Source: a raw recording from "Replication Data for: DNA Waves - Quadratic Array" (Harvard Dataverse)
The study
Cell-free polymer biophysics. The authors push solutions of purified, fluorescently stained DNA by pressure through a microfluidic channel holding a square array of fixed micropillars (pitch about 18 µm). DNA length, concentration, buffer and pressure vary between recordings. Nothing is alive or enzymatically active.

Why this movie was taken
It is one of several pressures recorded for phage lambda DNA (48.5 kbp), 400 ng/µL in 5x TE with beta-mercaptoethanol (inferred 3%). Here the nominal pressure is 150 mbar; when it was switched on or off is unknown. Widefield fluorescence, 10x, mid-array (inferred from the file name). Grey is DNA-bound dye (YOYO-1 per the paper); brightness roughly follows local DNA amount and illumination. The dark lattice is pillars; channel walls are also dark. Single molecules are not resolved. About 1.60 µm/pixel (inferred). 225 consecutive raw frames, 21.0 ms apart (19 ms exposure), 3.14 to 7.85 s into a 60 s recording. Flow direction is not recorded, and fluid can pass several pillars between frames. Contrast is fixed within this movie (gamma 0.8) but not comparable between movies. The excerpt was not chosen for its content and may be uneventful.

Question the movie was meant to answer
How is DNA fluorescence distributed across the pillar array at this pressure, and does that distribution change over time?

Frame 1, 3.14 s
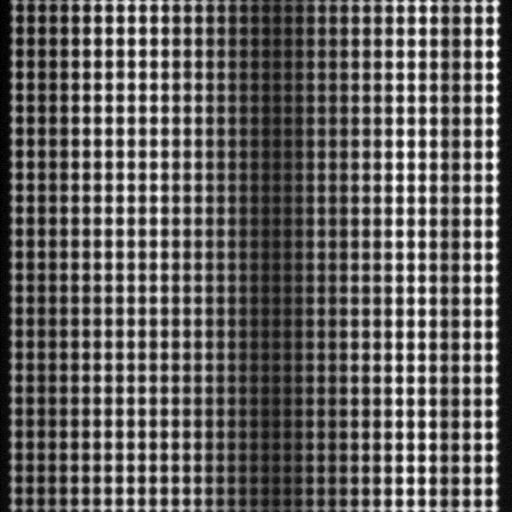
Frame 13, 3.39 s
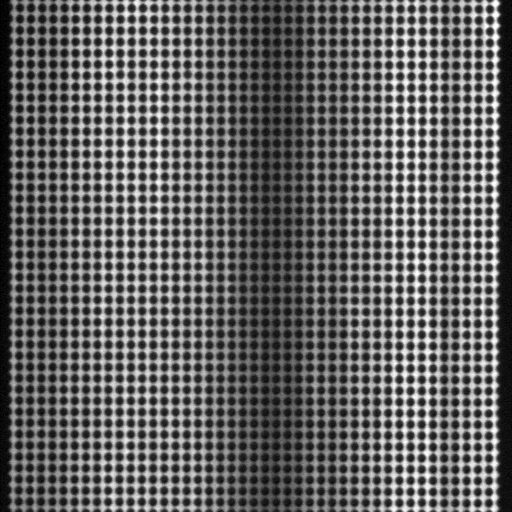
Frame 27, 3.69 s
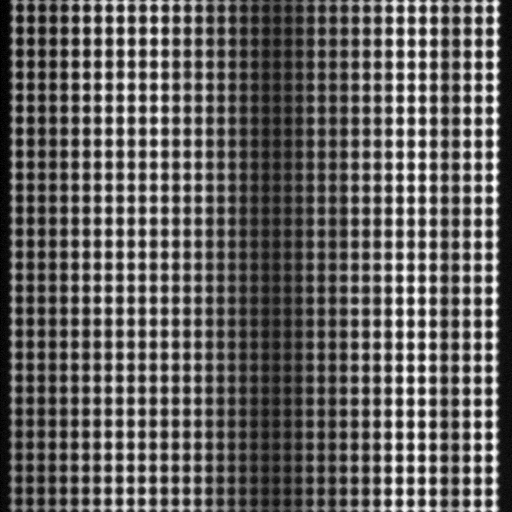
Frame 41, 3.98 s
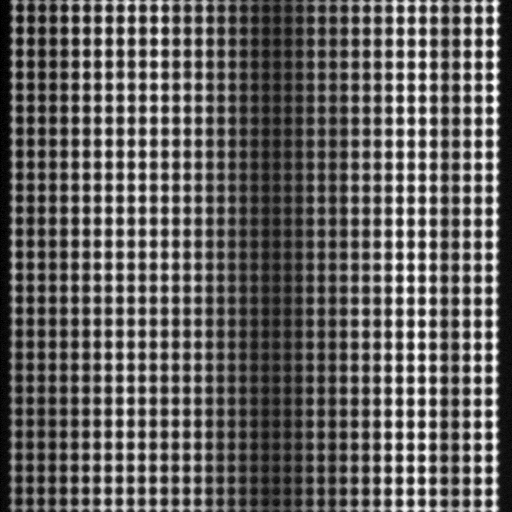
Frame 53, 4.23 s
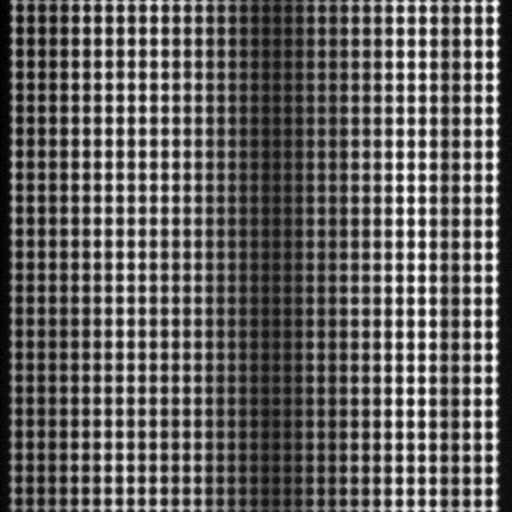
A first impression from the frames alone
A DNA-poor or poorly stained lane persists through about two view-lengths of flow. Seen: the lane keeps its columns, its core depth within about 1%, and its width along roughly 45 pillar rows for 4.7 s, while DNA patches move through it. The summary reports no lane at 300, 400 or 1500 mbar in this kind of array, which makes fixed lighting or pillar geometry unlikely. Inference: it is either an inherited stream from the inlet, or a low-pressure migration state that is lost when stronger elastic flow mixes the columns. The second possibility would be new and is not established by this excerpt.

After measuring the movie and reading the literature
Persistent dim stream in DNA flowing through pillars
In one 150 mbar recording (225 of 225 frames) a dim stream holds its place while about two fields of view of DNA solution flow past; it is probably an unmixed stream carried in from upstream, but its origin was not imaged and it is not known whether it holds less DNA or less dye.

What could not be tested comes first. The inlet, a repeat at 150 mbar, a mixed-sample control and the recording order are unavailable, so the origin of this lane is inferred from one movie.

Seen: the lane is in 225 of 225 frames. The same column is always the darkest interior one, at 0.41-0.43 of the median, in every band along the flow. It lies 1.5 columns off centre towards the brighter wall; its edges stay within about half a column and its core depth varies by 1.3%. Patches move bottom to top at 4.7-4.8 pixels per frame, so at least about two view-lengths pass. The reader's description holds, though the profile also has a step, a dim left margin and a one-column dip.

Projection, averaging and excerpting do not create it: it is in each consecutive raw frame. The excerpt does limit the claim, since 4.7 of 60 seconds cannot show how long it lasts. Display contrast is fixed within the movie and only ratios within a movie were compared.

It is not a permanent feature of optics or pillars. The field registers at zero shift with the 300, 400 and 1500 mbar movies, where 0 of 656 frames have a comparable lane. A shadow present only in this recording is unlikely but not formally excluded. The 50 mbar movie has another geometry. With one movie per pressure, pressure and recording history cannot be separated.

Whether the lane holds less DNA or less dye is unresolved. Patches in the core move at 1.02 times the flank speed (95% 0.98-1.04), where thinner fluid should move faster; stretched core data were correctly recovered as faster. Against this, slow brightness changes move up to 10% faster in the core over 192 pixels, though not over 320, and the speed measures disagree with one another. Shear thinning may also hide a contrast.

Inferred: an inherited, unmixed stream. With the bright speck masked, changes in the core travel up the field with the flow, and the lane does not develop along the view. Its lopsided shape also fits. A lane made by migration earlier in the array would also be fed from below and look constant, so that rival stays open.

The nearest opened paper, PMC10603618, runs two DNA streams side by side: overlap stays a thin line where waves are suppressed and grows where waves form. PMC9611613 shows semidilute DNA streams stable at low speed and undulating at high speed. Left as new is only an accidental example. The source paper was not in PubMed Central and was not read.

For users: do not read this excerpt's cross-channel profile as a pressure effect until the inlet or a 150 mbar repeat is checked.

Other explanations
1. Low-pressure migration or banding state that forms in the array and is erased by waves: about 13%. For: absent in 3 of 3 higher-pressure movies. Against: off-centre, irregular, with a separate one-column dip; little speed contrast. No development along one view of a roughly 8 mm array (length from a sister paper) does not exclude it.
2. Upstream obstruction or debris feeding different fluid into these columns: about 9%, a variant of inheritance. One bright speck in the core shows at least one particle; the inlet is not imaged.
3. Illumination or optics: about 2%. Against: same registered field, lane in 0 of 656 frames at the other pressures. A shadow present only in this recording cannot be formally excluded; brightness changes travelling through the lane do not test it.
4. Photobleaching of a slow lane: under 1%. The lane is not slow and depth does not grow along the flow.

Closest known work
Nearest: PMC10603618 (opened). Same: 400 ug/mL lambda DNA, 8 x 0.8 mm pillar array, sister work by its own citations. Two DNA streams run side by side; where waves are suppressed the overlap stays a thin line almost one pillar row wide, and waves widen it. Earliest waves at 150 and 330 mbar in its device 1. Differs: triangular pillars, deliberate two-colour feed. Left as new: only an unplanned lane in a single-sample recording with circular pillars.
- PMC9611613 (opened). Semidilute T4 DNA streams in a DLD array are stable at 53 and 630 um/s and undulate at 8.2 and 17 mm/s; 5x TE with 3% BME was used to improve staining homogeneity. Differs: deliberate sheathed stream, other DNA and array.
- PMC10893274 (opened). 400 ug/mL lambda DNA, quadratic array, YOYO-1 at 50:1; laminar at low velocity, waves at high. No steady lane found in the passages read.
- PMC6412290 (not opened; abstract opening). Elastic turbulence in multi-stream polymer channel flow.
- PMC6473764 (not opened; abstract opening). Model of stress-induced migration and shear banding, relevant to rival 1; not DNA.

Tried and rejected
- A first cross-correlation suggested the lane moved about 40% faster than its flanks. The speed-brightness correlation weakened with lag (r 0.75 to 0.19) and the difference went after masking one bright speck and using a shift-and-average estimate. Rejected.
- Core lags in a check did not mask that speck and jumped to negative values beyond 320 px. Replaced by a check (speck masked, forward and reverse lags compared).
- One of 15 three-column groups (columns 30-32) moved at 3.6 px/frame against 4.4-4.9 for the other 14, core included. Unexplained, and not in the lane.
- Three speed measures disagree (patches 4.7-4.8, slow changes 5.6-6.4, speck 7.2 px/frame), so patch speed may not equal fluid speed.
- Left-shoulder drift as an upstream change: lags inconsistent. Not used.
- Speeds at 300 and 400 mbar: lags near zero, ambiguous or aliased. Not used.
- Fast specks outside the lane for comparison: none clear.
- 50 mbar as control: different geometry.

